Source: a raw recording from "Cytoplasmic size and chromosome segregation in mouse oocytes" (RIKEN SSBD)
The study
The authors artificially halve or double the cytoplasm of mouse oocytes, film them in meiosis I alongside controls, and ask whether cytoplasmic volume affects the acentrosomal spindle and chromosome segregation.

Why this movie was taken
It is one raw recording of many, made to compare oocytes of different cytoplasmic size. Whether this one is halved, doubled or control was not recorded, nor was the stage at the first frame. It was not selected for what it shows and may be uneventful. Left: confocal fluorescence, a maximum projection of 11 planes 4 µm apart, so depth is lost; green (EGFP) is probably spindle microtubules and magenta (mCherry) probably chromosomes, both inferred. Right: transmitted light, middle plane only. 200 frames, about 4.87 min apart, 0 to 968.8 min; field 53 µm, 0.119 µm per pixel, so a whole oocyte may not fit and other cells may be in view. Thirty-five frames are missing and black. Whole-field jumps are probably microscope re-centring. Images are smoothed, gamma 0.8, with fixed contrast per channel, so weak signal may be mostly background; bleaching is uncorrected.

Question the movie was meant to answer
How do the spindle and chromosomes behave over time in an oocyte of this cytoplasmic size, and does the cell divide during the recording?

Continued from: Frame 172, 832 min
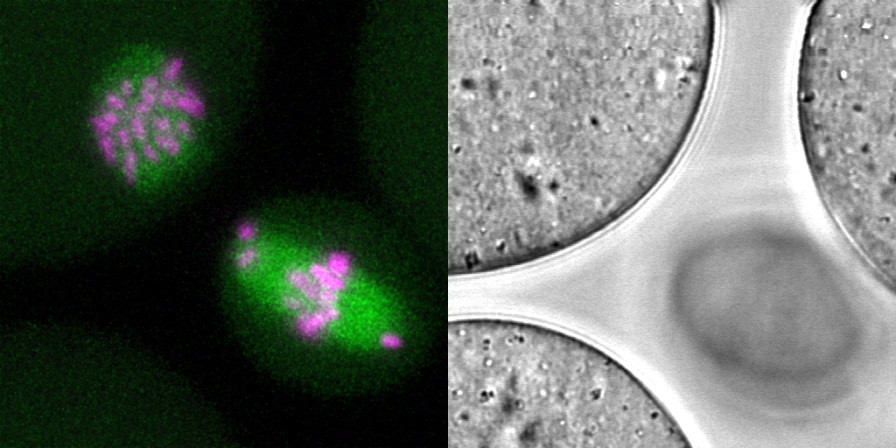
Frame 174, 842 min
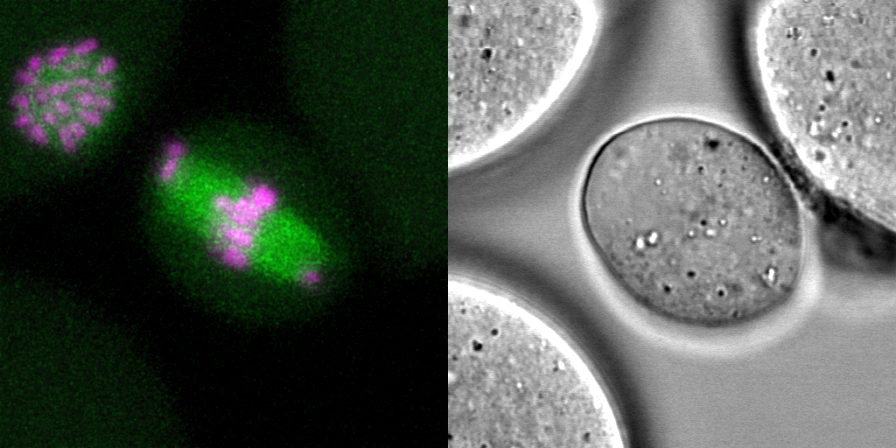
The small cell's spindle still has not aligned all its chromosomes, and its stray bodies look persistently stuck. Two remain near one pole and one near the other, while the midway chromosomes form a more continuous, narrower band about 6 µm thick. Slow congression within the band could explain this, but a slight turn could too. The polar chromosomes probably lack stable attachment to the opposite pole. A single central band remains, so anaphase is not evident.

The small cell's equator is now in the middle plane, showing an intact membrane and granular cytoplasm about 25 µm across, compared with a spindle about 22 µm long. The spindle therefore nearly fills the cell, which supports limited space as a possible constraint. It is probably a polar body, but which oocyte it came from remains open.

The oocyte's chromosomes stay in a 12–13 µm disc of roughly 20 well-spaced bodies, consistent with continued metaphase II arrest. Microtubules are now seen mostly among them rather than beyond the rim, so its spindle has probably turned more end-on; their dimming may partly reflect depth.

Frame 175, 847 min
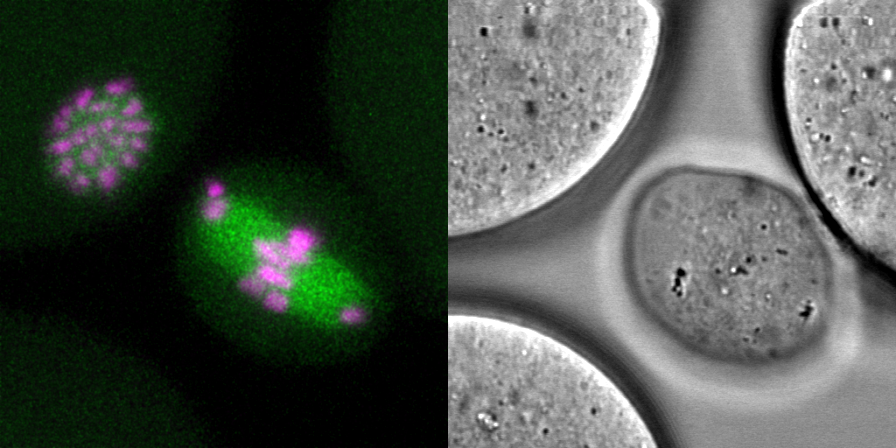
Neither spindle visibly advances over these five minutes. In the small cell, the three stray chromosomes keep their places, two near one pole and one near the other, about 21–22 µm apart from end to end as before. Ordinary congression would be expected to bring them inward along the spindle, so their persistence supports faulty or one-sided kinetochore attachment, although five minutes is short. The two at one pole are now better resolved, and the midway belt looks slightly looser, with separate bodies at its edge. The granules also reverse contrast and the cell outline narrows slightly, so the focal depth has changed, and a new viewing depth or slight roll explains this better than real loosening. The belt remains single, with no sign of anaphase.

The oocyte's roughly 20 chromosomes remain evenly spread in a disc 12–13 µm across, with microtubules among them, as expected for a metaphase II spindle held in arrest and seen nearly end-on.

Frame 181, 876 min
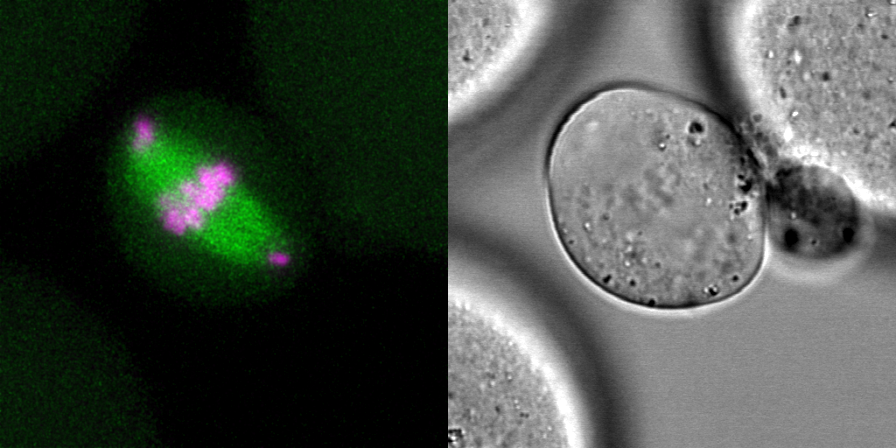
The small cell keeps its spindle metaphase-like but cannot align every chromosome. The stray bodies stay at the poles for another 29 minutes, and the pole-to-pole length holds near 22 µm. The two sharing a pole come to overlap, probably through a slight roll. The central belt looks more continuous at times, though it fluctuates, and it never splits. The strays therefore probably lack stable attachment to both poles. A checkpoint signal from them or meiosis II arrest could each be holding off anaphase.

A new focal depth shows the cell smooth and about 26 µm wide, pressed against a dark, granular body about 11 µm across that has no evident reporter signal. This may be a degenerating polar body or fragment. It does not settle where the small cell came from: either oocyte's polar body, or a small cytoplasmic fragment with its own polar body, would look similar.

Before leaving view, the oocyte's spindle tips, showing microtubules beside its chromosome disc by 867 min. No separated sets were visible, so arrest still fits, but it can no longer be followed here.

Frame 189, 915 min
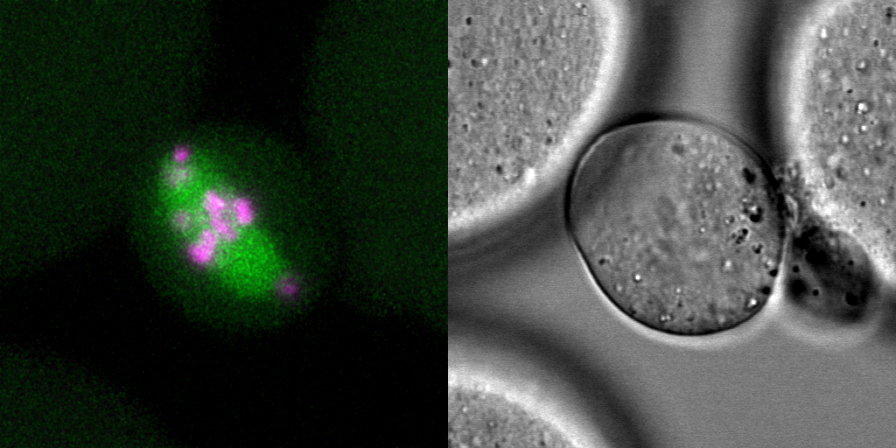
The small cell still holds a metaphase-like spindle with incomplete alignment, and its slow turn now shows the chromosomes from a new angle. The central belt is compact at 881 min, then loosens by 910–915 min into separate bodies, including a faint one outside the main group. Over the same interval the strays' end-to-end distance shortens slightly, from about 22 to 20 µm, and the spindle axis rotates by several degrees. Tilt would explain both, since it opens a plate seen edge-on, though some real loosening is possible. The belt does not split into two sets, so anaphase is not evident.

The two strays that overlapped at one pole reappear as a bright and a dim body, supporting a roll as the cause of their overlap. None has clearly joined the belt in over 80 minutes, strengthening the case for faulty attachment. Microtubules on the two-stray side look slightly dimmer at 915 min, but by less than a tenth compared with 881 min and after being brighter at 896–905 min, so the spindle shows no sustained loss of polymer.

The cell remains about 26 µm wide with the dark body beside it, and shows no furrow.

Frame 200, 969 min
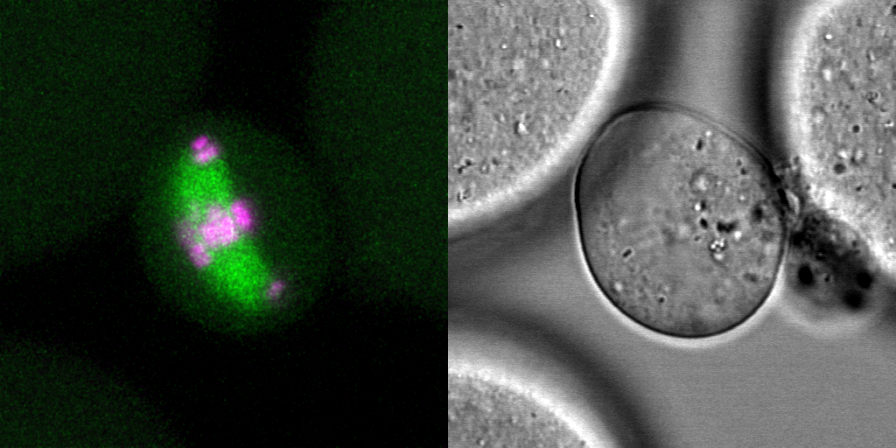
The small cell ends the recording with its spindle still bipolar and metaphase-like, and its stray chromosomes still at the poles. The central belt stays loose until about 960 min and is tighter at 969 min without splitting, and no furrow forms, so anaphase is not evident. A granule cluster moves inward from the cell's edge as the spindle axis turns about 15°, which supports continued rolling.

The two strays at one pole draw together at its tip, while the opposite one looks two-lobed from 935 to 959 min, possibly sister chromatids still joined. Over two hours without clear congression makes faulty attachment more likely.

Microtubule brightness on the two-stray side fluctuates and ends as high as before, so the spindle is not losing polymer there. The strays' end-to-end distance falls a little further, to about 19 µm, but the microtubule spindle stays about 20–21 µm long. The spindle itself is therefore not clearly shortening; the strays drawing together at one tip, with rolling, can account for the change.

The followed oocyte thus visibly completed one division; its second remained unseen while it could be tracked.

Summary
Mouse oocytes segregate chromosomes without centrosomes: microtubules gather around condensed chromosomes, sort into two poles and pull homologues into line, and an off-centre division then discards one set in a polar body. Here the germinal vesicle, with a microtubule focus at its side, was present at 10 min and gone by 15 min. The spindle elongated to about 30 µm near 105 min and settled to about 26 µm by 127 min. Alignment was slow, and repeated spindle tilting obscured it; a belt formed by 355 min and the plate was tight by 409 min. Anaphase I began between 462 and 477 min, and the polar body pinched off mainly between 487 and 497 min. The oocyte skipped interphase: microtubules refilled its chromosome group by 570 min, the spindle was elongated by 574 min, and chromosomes were belted on a spindle about 20–21 µm long by 633–652 min. It showed no anaphase II until it left view after 867 min, consistent with metaphase II arrest. From 823 min a small cell, probably a polar body but of uncertain parent, showed its own bipolar spindle with three persistently unaligned chromosomes.

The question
The movie answers this partly. The oocyte clearly divides once: joined homologues at 462 min are two sets by 477 min, and at 536 min one set lies in the oocyte and one in the polar body. The spindle assembled and elongated, and chromosomes congressed slowly; no lagging chromosome was resolved. The two sets' chromatin signals were roughly equal from 501 to 536 min, within about a fifth, and the later oocyte spindle held roughly 20 bodies (832 min). Both fit correct segregation, but neither would reveal an error of one chromosome. Anaphase II was not seen. The effect of cytoplasmic size cannot be judged. The arc suggests a diameter of about 60–63 µm. Two sibling recordings of oocytes with one germinal vesicle give about 61 µm, while a third holds two germinal vesicles and builds a much larger spindle. This oocyte is therefore unlikely to be doubled and may be halved, but no recording is labelled as a control.

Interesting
First, the small cell's spindle (832–969 min) spans about 20–22 µm inside a cell about 25 µm wide, close to the oocyte's second spindle despite roughly one-fifteenth of the volume. The two hold similar amounts of chromatin, so volume alone may not set length in this range; shared chromatin content or cytoplasmic composition could. Exchanging germinal vesicles between mouse and pig oocytes points to cytoplasmic components rather than volume or nuclear material (PMC4728387). Confidence is moderate; tilt and uncertain parentage limit it. Test with three-dimensional measurements and continuous lineage tracking.

Second, three chromosomes, each about one-twentieth of the cell's chromatin and so probably single dyads, stay at that spindle's poles for over two hours. Faulty attachment is probable; crowding or missing cytoplasmic factors might cause it. Test by staining kinetochores, cold-stable microtubules and Mad2, and by enlarging polar bodies through cell fusion.

Third, by 570 min the oocyte's chromosomes spread on new microtubules while the polar body's remained compact. The two cells may restart CDK1 activity or microtubule nucleation at different times. Confidence is moderate: the polar body was moving out of depth here, but two sibling recordings show the same contrast. Test with CDK1 activity sensors and deeper imaging, then transfer oocyte cytoplasm into fresh polar bodies.

